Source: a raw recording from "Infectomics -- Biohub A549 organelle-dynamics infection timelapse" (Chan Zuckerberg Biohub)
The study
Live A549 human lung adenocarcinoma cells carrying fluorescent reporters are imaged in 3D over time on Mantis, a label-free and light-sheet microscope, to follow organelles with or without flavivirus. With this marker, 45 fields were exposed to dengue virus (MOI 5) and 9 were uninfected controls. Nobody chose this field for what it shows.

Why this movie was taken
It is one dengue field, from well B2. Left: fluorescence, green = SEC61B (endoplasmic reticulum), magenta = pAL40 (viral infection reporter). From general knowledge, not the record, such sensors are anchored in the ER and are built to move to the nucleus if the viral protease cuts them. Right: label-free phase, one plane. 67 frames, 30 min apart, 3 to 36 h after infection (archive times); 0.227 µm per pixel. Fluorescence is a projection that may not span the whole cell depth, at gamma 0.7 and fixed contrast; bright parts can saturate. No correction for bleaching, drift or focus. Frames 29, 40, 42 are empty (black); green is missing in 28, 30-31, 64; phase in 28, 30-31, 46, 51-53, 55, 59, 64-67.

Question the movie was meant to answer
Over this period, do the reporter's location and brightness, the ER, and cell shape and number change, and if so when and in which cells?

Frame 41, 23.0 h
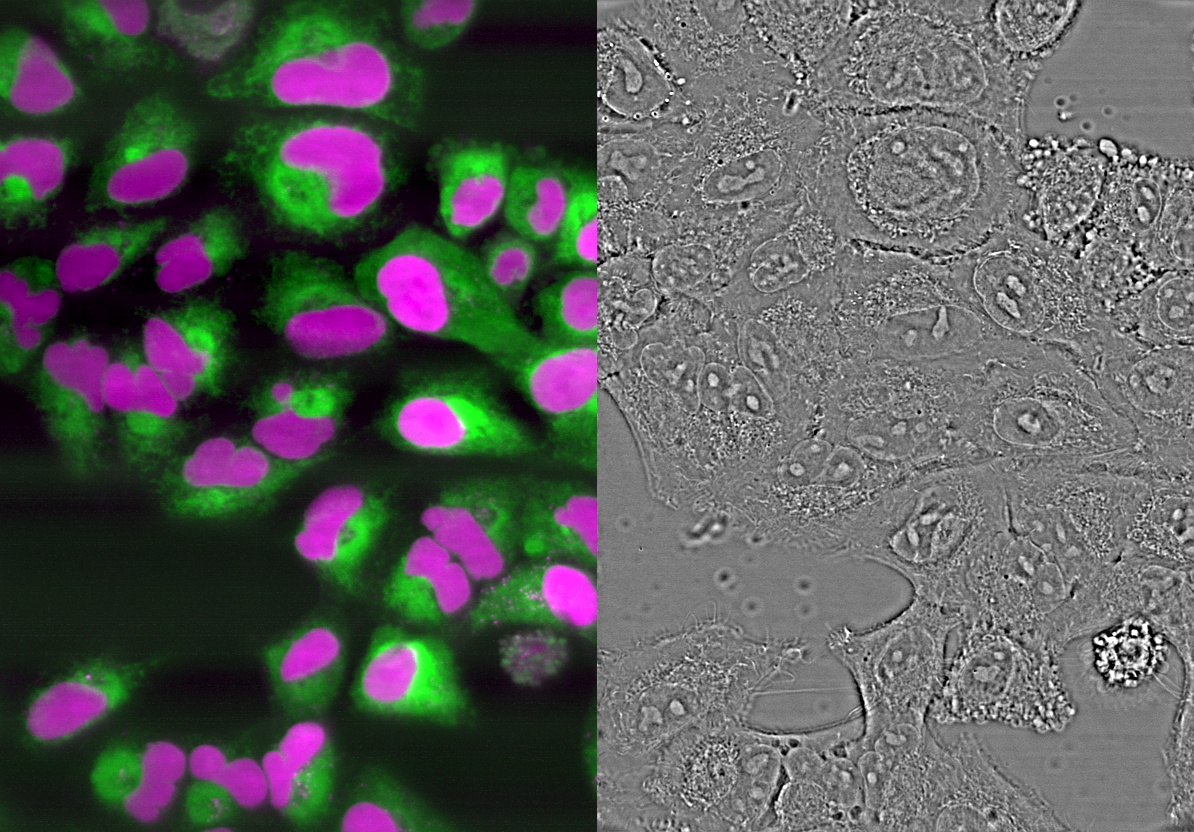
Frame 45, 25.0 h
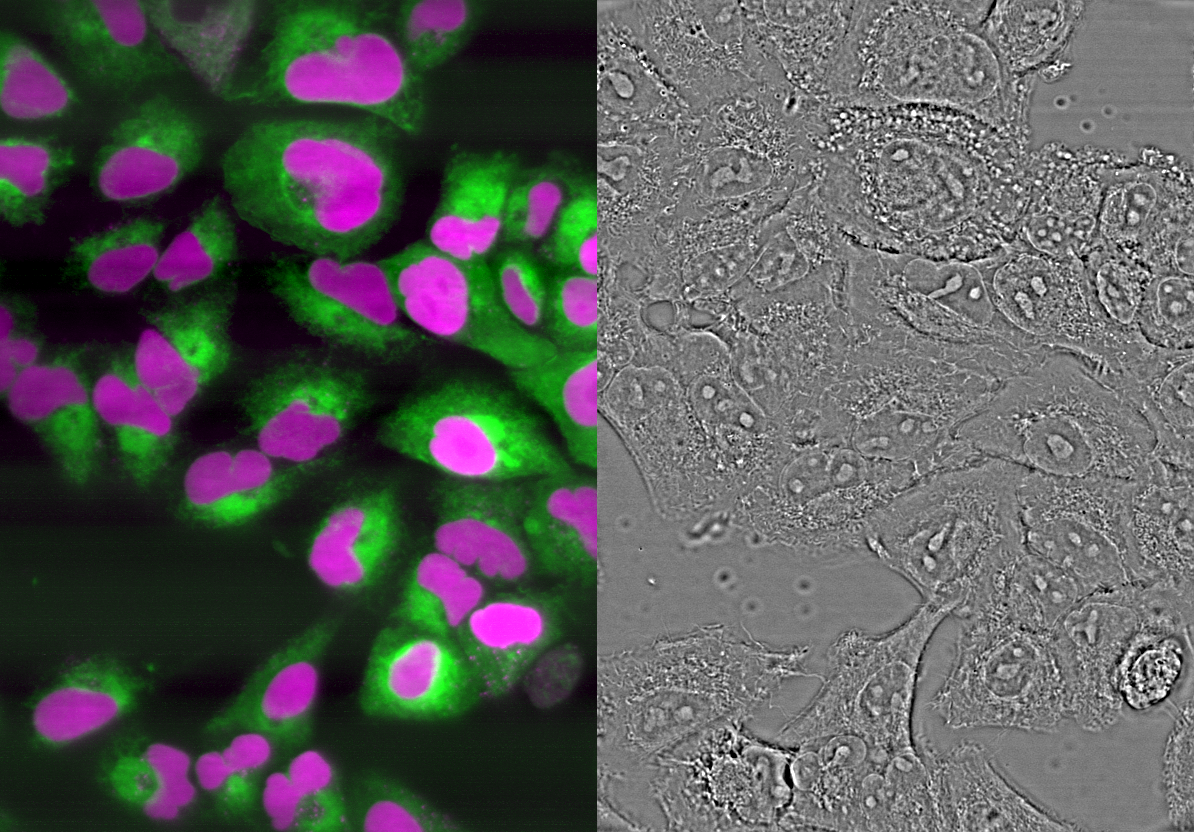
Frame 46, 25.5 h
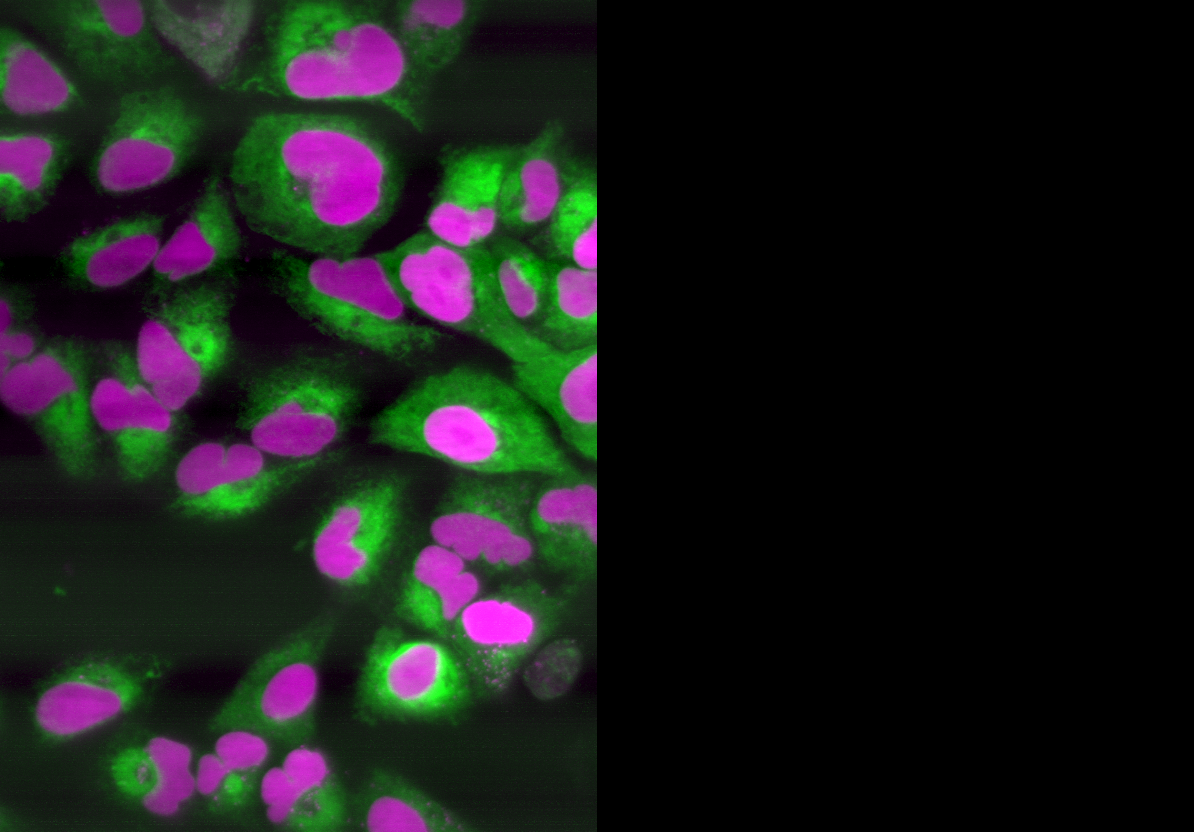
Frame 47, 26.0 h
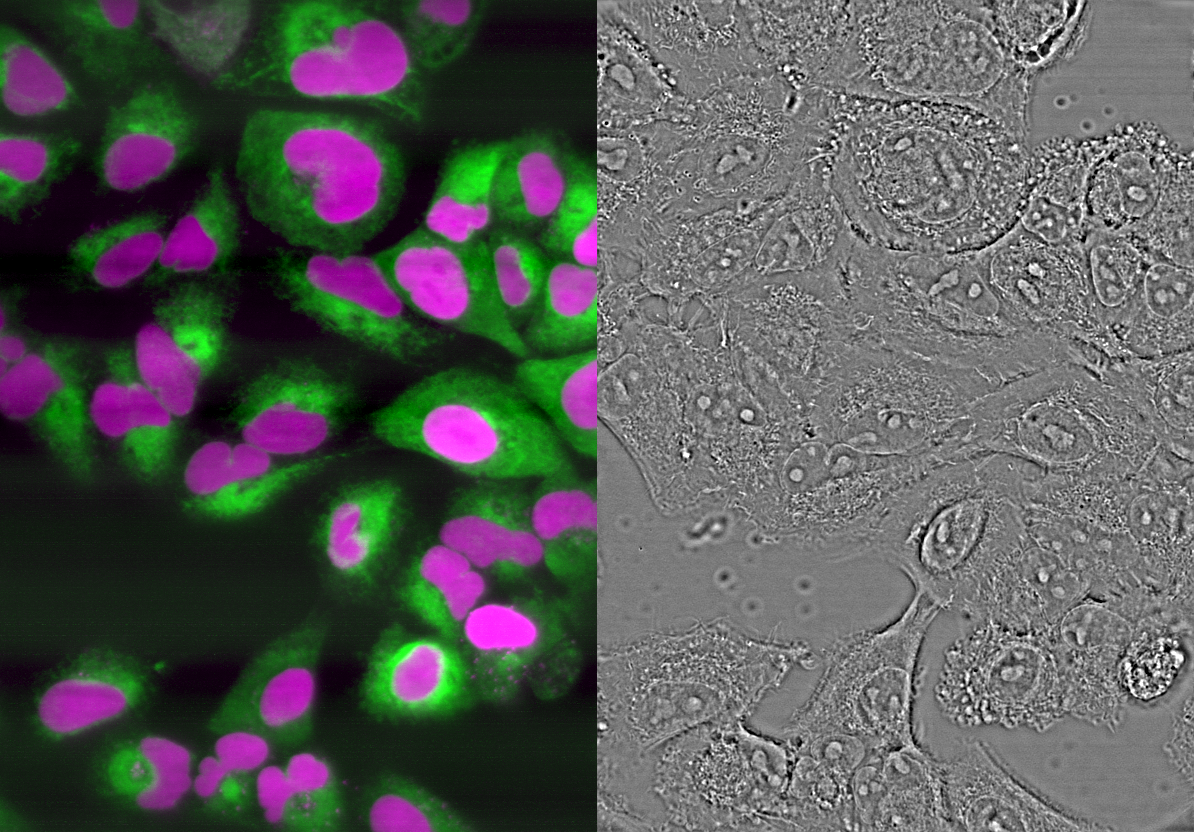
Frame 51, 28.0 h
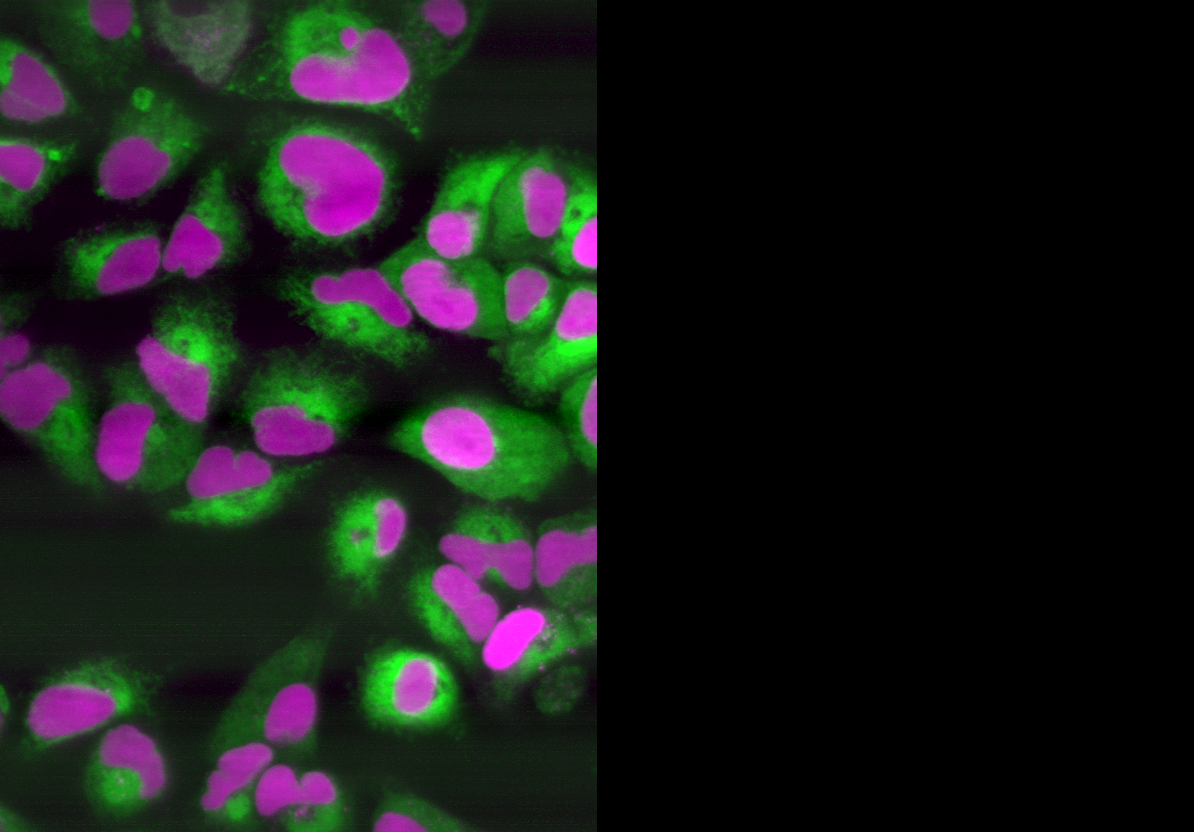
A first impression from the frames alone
Probable sisters of an unequal division diverge: one contracts and becomes ER- and reporter-bright, the other's nucleus lobulates and fades. Seen: at 23 h one daughter nucleus is clearly smaller. From about 31 h a small cell here, which I trace to it, contracts and has one of the brightest SEC61B signals nearby. Reporter and SEC61B overlap in a bright rim around its shrinking nucleus to 36 h. The nucleus I trace to the larger daughter becomes multi-lobed by about 30-32 h, then shrinks and dims more than its neighbours by 36 h, with no mitosis seen. Inference: unequal chromosome or viral inheritance could set different fates. Reporter around a filled nucleus could mean newly made uncleaved sensor, leakage, or simply a thick rounded cell. The notes follow neither cell to the end.

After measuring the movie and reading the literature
Unequal sister cells later part ways in infection
In one dengue-exposed cell that split very unequally at about 22-23 h, the small daughter's endoplasmic reticulum brightened while the large daughter's nucleus became lobed, shrank and lost its reporter, but a near-equal pair in another well parted in a similar way, so the unequal split need not be the cause.

What cannot be claimed comes first. That unequal inheritance sets fate needs several comparably unequal pairs, control pairs, and DNA or viral RNA measurements. I found one such pair among seven, no control pair was measured, and the last cannot be run on these data. The one informative comparison came out against it: a near-equal pair in well B4 (119 and 122 µm2) also parted, one daughter gaining reporter and ER signal (x1.62, x1.52) and the other losing both (x0.47, x0.41) with a lobed nucleus. A second B4 pair lost one daughter and the other faded; a B3 pair stayed alike.

The lineage itself is real. A cell with cleaved reporter enters mitosis at 22 h, stretched between neighbours, and gives two daughters by 23 h, both followed to 36 h. Mother's nuclear reporter, 83, is close to the daughters' sum, 67 + 23. The small daughter holds about 26%, against 38-48% for the lesser daughter in six other pairs.

The two then diverge. The small nucleus settles near 80-90 µm2 with steady reporter while its perinuclear SEC61B nearly doubles. The large nucleus becomes lobed, shrinks from 110 to 40 µm2 and loses about four fifths of its reporter, more than its neighbour or the field median.

Three details fail: there is no reporter rim, only a blurred nuclear edge over bright ER; the small nucleus does not shrink substantially; and contraction of the body could not be measured.

Neither course is unique. Seven of 59 nuclei in four infected movies faded as far, and vacuolated cells appear late in other fields, as in the large daughter. The small cell's ER gain was the largest of those 59, but that set excluded edge cells, one of which was about as ER-bright. Late local ER maxima in two controls overlap those in infected movies. A nearby undivided cell lost a bright ER ring as its nucleus enlarged.

Projection could produce part of the ER rise, through thickening or inward movement, and background and black level shift between frames 61 and 62. It is unlikely to produce the nuclear shrinkage up to frame 63, since phase agrees; after that it is untested. It cannot easily produce the unequal division, seen in area and summed reporter together.

Perinuclear ER brightening in dengue is published (PMC9640912), as is unequal division of poorly rounded cells (PMC7619237). What is left is one well-followed case.

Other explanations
1. Size or content inheritance sets the fates: about 8%. For: the large inequality and strong divergence. Against: 1 pair; a near-equal B4 pair diverged similarly; both daughters were reporter-positive from the start. DNA and viral RNA are not measured.
2. The ER-bright state is only cell compaction or thickness: about 14% as the whole account of the small cell. For: it is a projection; a nearby undivided cell fell from a ring of 54 at 18.5 h to about 31 at 30 h as its nucleus enlarged from 157 to 193 µm2. Against: the small nucleus shrank little and fixed-disc SEC61B rose about 70%, though inward movement could add to that.
3. Depth loss or bleaching explains the fading: about 4%. The sister held steady and phase shows a smaller nucleus to frame 63; frames 64-67 are untested.
4. Tracking error: about 2%.
5. Uncleaved sensor or leakage around the small nucleus: no excess reporter outside it.

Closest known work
Nearest: PMC9640912 (opened in passages), FlavER reporter in dengue-infected live cells. Same: cleaved reporter enters nuclei and perinuclear ER signal rises with infection; the text and Figure 8 caption say this is plotted. Differs: U2OS cells, 20-24 h; the passages retrieved show no sister pairs, nuclear lobulation or reporter loss.
PMC7619237 (opened in passages): cells that fail to round at mitosis give daughters of unequal size and state. Differs: endothelial and other motile cells, no virus.
PMC12829991 (opened in passages): colon adenocarcinoma lines divide unequally in size. Differs: no infection or fate.
PMC3382600 (abstract only): confinement increases asymmetric division.
Searches on sister cells or unequal viral inheritance in infection gave no matching dengue result. Left as new: only this one followed case of an unequal division during infection, with no shown consequence of the inequality.

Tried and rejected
Reporter-positive rim (rejected). Shrinking small nucleus (rejected). Cell footprints by two watershed methods (unreliable). Depth loss as the cause of the large nucleus's shrinkage (unlikely to frame 63). The small cell as uniquely ER-bright (rejected: an edge cell matched it). Unequal size as necessary for divergence (rejected: near-equal B4 pair). Of the six comparison pairs, pair 1 of this movie merged in segmentation and could not be followed; pair 2 was followed for only 3 h; one cell of pair 0 left at the edge, so its final nuclear values (x0.23) are invalid. A later B3 division lacks nuclear reporter. Correction: an earlier draft gave the B3 comparison division as B4.

